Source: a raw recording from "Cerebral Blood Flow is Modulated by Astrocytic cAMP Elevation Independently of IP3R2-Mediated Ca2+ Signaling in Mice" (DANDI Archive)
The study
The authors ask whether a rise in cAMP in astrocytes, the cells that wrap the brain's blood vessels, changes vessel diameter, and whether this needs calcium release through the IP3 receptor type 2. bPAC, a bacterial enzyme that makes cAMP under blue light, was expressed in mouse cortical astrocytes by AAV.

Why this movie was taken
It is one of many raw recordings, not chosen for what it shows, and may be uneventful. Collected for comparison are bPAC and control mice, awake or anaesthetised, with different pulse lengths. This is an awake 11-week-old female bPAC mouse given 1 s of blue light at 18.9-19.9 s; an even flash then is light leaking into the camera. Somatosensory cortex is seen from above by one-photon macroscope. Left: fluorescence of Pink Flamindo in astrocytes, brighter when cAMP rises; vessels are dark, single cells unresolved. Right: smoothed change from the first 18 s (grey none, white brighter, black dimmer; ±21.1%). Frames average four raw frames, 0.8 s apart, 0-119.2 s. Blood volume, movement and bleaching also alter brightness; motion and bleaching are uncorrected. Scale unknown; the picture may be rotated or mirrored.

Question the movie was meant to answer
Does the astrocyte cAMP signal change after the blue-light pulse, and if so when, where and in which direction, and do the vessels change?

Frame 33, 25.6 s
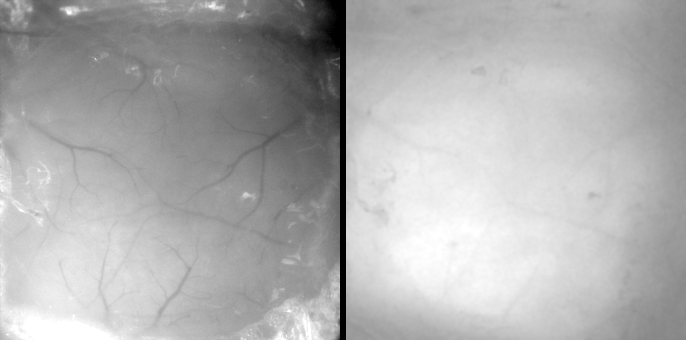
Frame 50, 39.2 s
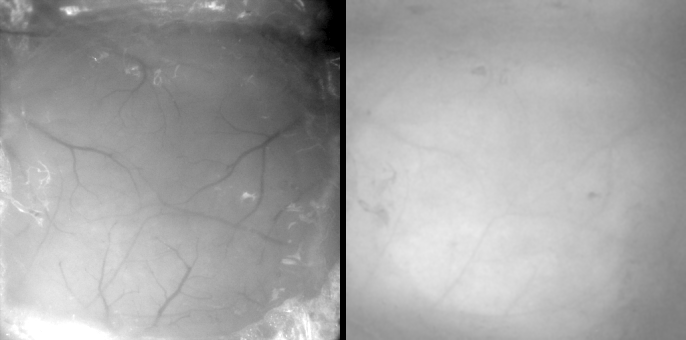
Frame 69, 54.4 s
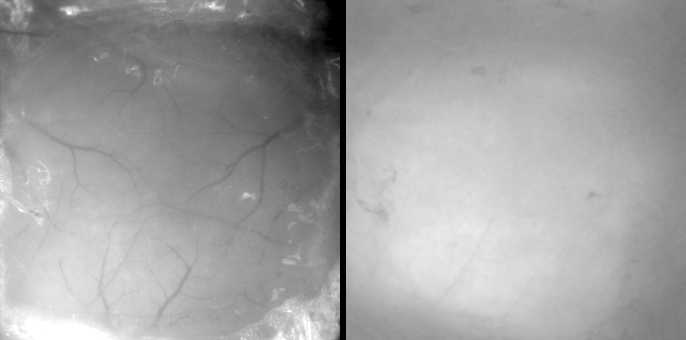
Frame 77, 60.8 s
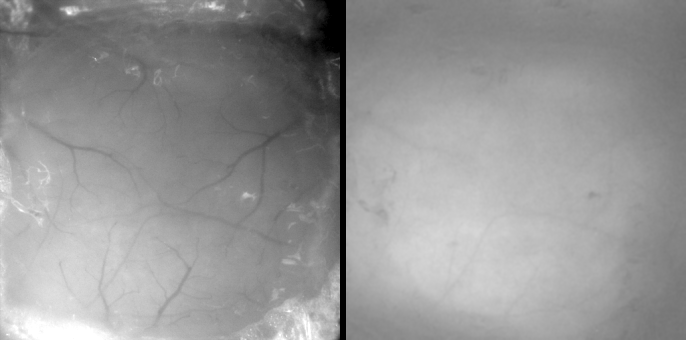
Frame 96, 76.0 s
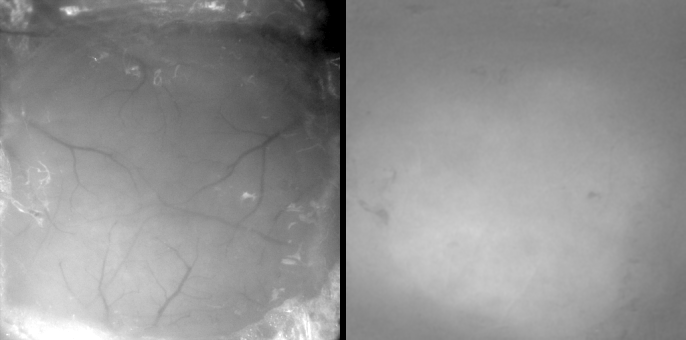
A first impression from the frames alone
The cortex reverses rank: a flank that responded strongly loses its astrocyte cAMP signal before its neighbour. Seen: just after the pulse the strongest signal is in the lower and left part of the responsive area, and the upper-left flank is about as bright as the opposite side. From about 74 s that flank darkens as a distinct patch. By 88-91 s it is below its starting level while the opposite side is still raised. Inference: dose alone, with the same clearance everywhere, predicts that the order of areas is kept, so a reversal suggests regional differences in phosphodiesterase activity, bPAC shut-off or sensor saturation. Saturation could hide a higher true cAMP load on the side that lasts. Local blood volume, uneven bleaching and smoothing or compression of the map (part of the patch edge looks straight) are the main alternatives.

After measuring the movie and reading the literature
Brighter cAMP flank fades before its neighbour
In all four one-second-pulse recordings opened from awake bPAC mice (two animals), the side of the cortex with the stronger astrocyte cAMP signal later becomes the dimmer side; the cause is untested, and uneven light and sensor conditions are more likely than a regional difference in cAMP breakdown.

What is untested comes first: the files contain no beam map, expression map, haemoglobin correction or enzyme test, so the cause of this effect is not shown.

What is seen is solid. After the pulse the upper-left flank carries 3.9% more signal than the opposite flank; the difference crosses zero at 80.8 s, reaches -1.5% at 99 s and then shrinks (pre-pulse SD 0.18%). By random region pairs the reversal holds in 435 of 480 here, 498 of 499 in this mouse's other awake recording, and more weakly, 340 of 497 and 270 of 486, in a second animal. It appears in 23 of 429 pairs at 200 ms under anaesthesia, and the control had no early left lead to reverse. Thus four awake recordings, but only two animals. Drift is at most 0.1 px, and the unsmoothed panel shows it, so map smoothing did not create it. The excerpt ends before recovery is complete.

The first reader argued that uniform clearance must preserve the order of areas. That assumes every area converts cAMP to brightness alike. If local expression and background scale the height while cAMP load sets the duration, order can swap. Two findings favour this. Early and late maps are alike in both animals (r about 0.9) though their vessels do not match, pointing to optics or common mounting; and sites rising fastest with the short pulse last longest with the long one (rho 0.93).

Several measurements go the other way. A control mouse's post-pulse residual resembles the late maps (rho about 0.9), but so do 11-13 of 132 arbitrary humps, so it is not a specific dose map. A model built on it under-predicts the flank reversal in all four recordings, with the wrong sign in three. The estimated dose on the two flanks is nearly equal. Half-times at 1 s do not differ consistently. The left flank falls sooner at 200 ms too (180 of 200 pairs), which lower dose or faster breakdown would both give. The left-right difference also follows fast global fluctuations (r 0.48-0.77), so blood volume may contribute, although removing vessel pixels leaves the reversal intact.

I therefore give about 55% to uneven light, expression and sensor scaling, 17% to regional clearance or bPAC shut-off, and 15% to blood volume. The nearest work opened, on Pink Flamindo with bPAC (PMC5544736), reports that amplitude and duration depend on light duration and that the sensor saturates in cells. What is left is a cautionary in vivo case: in this preparation peak brightness does not predict how long the signal lasts. The source paper could not be read.

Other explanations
1. Regional cAMP breakdown or bPAC shut-off, about 17%. For: the left flank reaches half-fall earlier at 200 ms in 180 of 200 random pairs and 180 of 180 same-row pairs, median 1.8 and 1.4 s; fine late texture repeats within animals (r 0.88, 0.97) but not between them (0.18); the light-geometry model under-predicts the reversal. Against or neutral: slightly lower dose on the left gives the same timing; patchy expression gives the same texture (early maps show it too, r 0.94 and 0.99 within animals); broad map shared across animals, though a shared anatomical map with like mounting is not excluded.
2. Blood volume, about 15%. For: the left-right difference follows fast global fluctuations (slope 0.12-0.18, r 0.48-0.77 in bPAC movies), so the left flank is more affected by them, and a 3% global fall could supply roughly 0.4-0.5% of the reversal (inference). The control lacks the cAMP rise and cannot exclude cAMP-driven dilation. Against: the reversal survives removing vessel pixels; vessel-to-tissue contrast changes at 89-99 s are small in main (+0.30 left, -0.06 right, near the pre-pulse SD). Diffuse capillary blood was not measured.
3. Uneven bleaching or excitation drift, about 8%. Against: recovery after 99 s in main; control late left-right difference +0.27%. For: rec_16130310 does not clearly recover by 117 s.
4. Remaining mixtures and unknown, about 5%. Light leak or direct sensor photoactivation is gone within about 1 s in the control and cannot act at 80 s.

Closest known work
Nearest: PMC5544736 (opened by passages), Harada et al. 2017. Same: Pink Flamindo with bPAC; peak amplitude and duration depend on blue-light duration; the sensor signal saturates at about 2.5-fold with forskolin+IBMX in HeLa. Differs: cultured cells, no spatial map, no swap between height and duration.
PMC8522238 (opened by passages). Same: longer light gives larger and longer cAMP-driven currents, and amplitude saturates. Differs: neurons, electrical read-out.
PMC3831346 (opened by passages). Same: two cell populations with different height and duration, attributed to phosphodiesterase. Differs: striatal neurons in slices, and there the higher response lasts longer.
PMC11095934 (opened by passages). Blue light brightens mApple-based red sensors. Differs: dopamine sensor, background to the control residual only.
Left as new: only the in vivo demonstration that the spatial order of peak brightness and of persistence differ in this preparation.

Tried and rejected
- Pulse-frame leak as dose map: 45% of the central control field is clipped and in bPAC movies it is mixed with the cAMP rise.
- Control residual as a specific dose map: not specific, matched by about 9% of arbitrary humps.
- Whole-trace half-times at 1 s: do not show the effect consistently; in main the left flank's half-time is LATER (68.8 vs 64.8 s), in the other three it is equal or within 1 s, and only the 25% and 15% levels come earlier on the left.
- Fine-scale ratio of 200 ms to 1 s amplitude: returned no number.
- Early-map-only prediction: wrong sign in 4 of 4.
- Could processing have made it? The right panel's smoothing and clipping did not, since the left panel shows it. Averaging four raw frames (0.8 s) cannot create a 40 s change. The excerpt (raw frames 231-830 of 1600) cuts off the end of recovery, so whether the difference returns to zero, and the slow drift, are unknown. One-photon imaging mixes depths and blood absorption, which could contribute and was not corrected. Lossy compression would not repeat across files at this size.

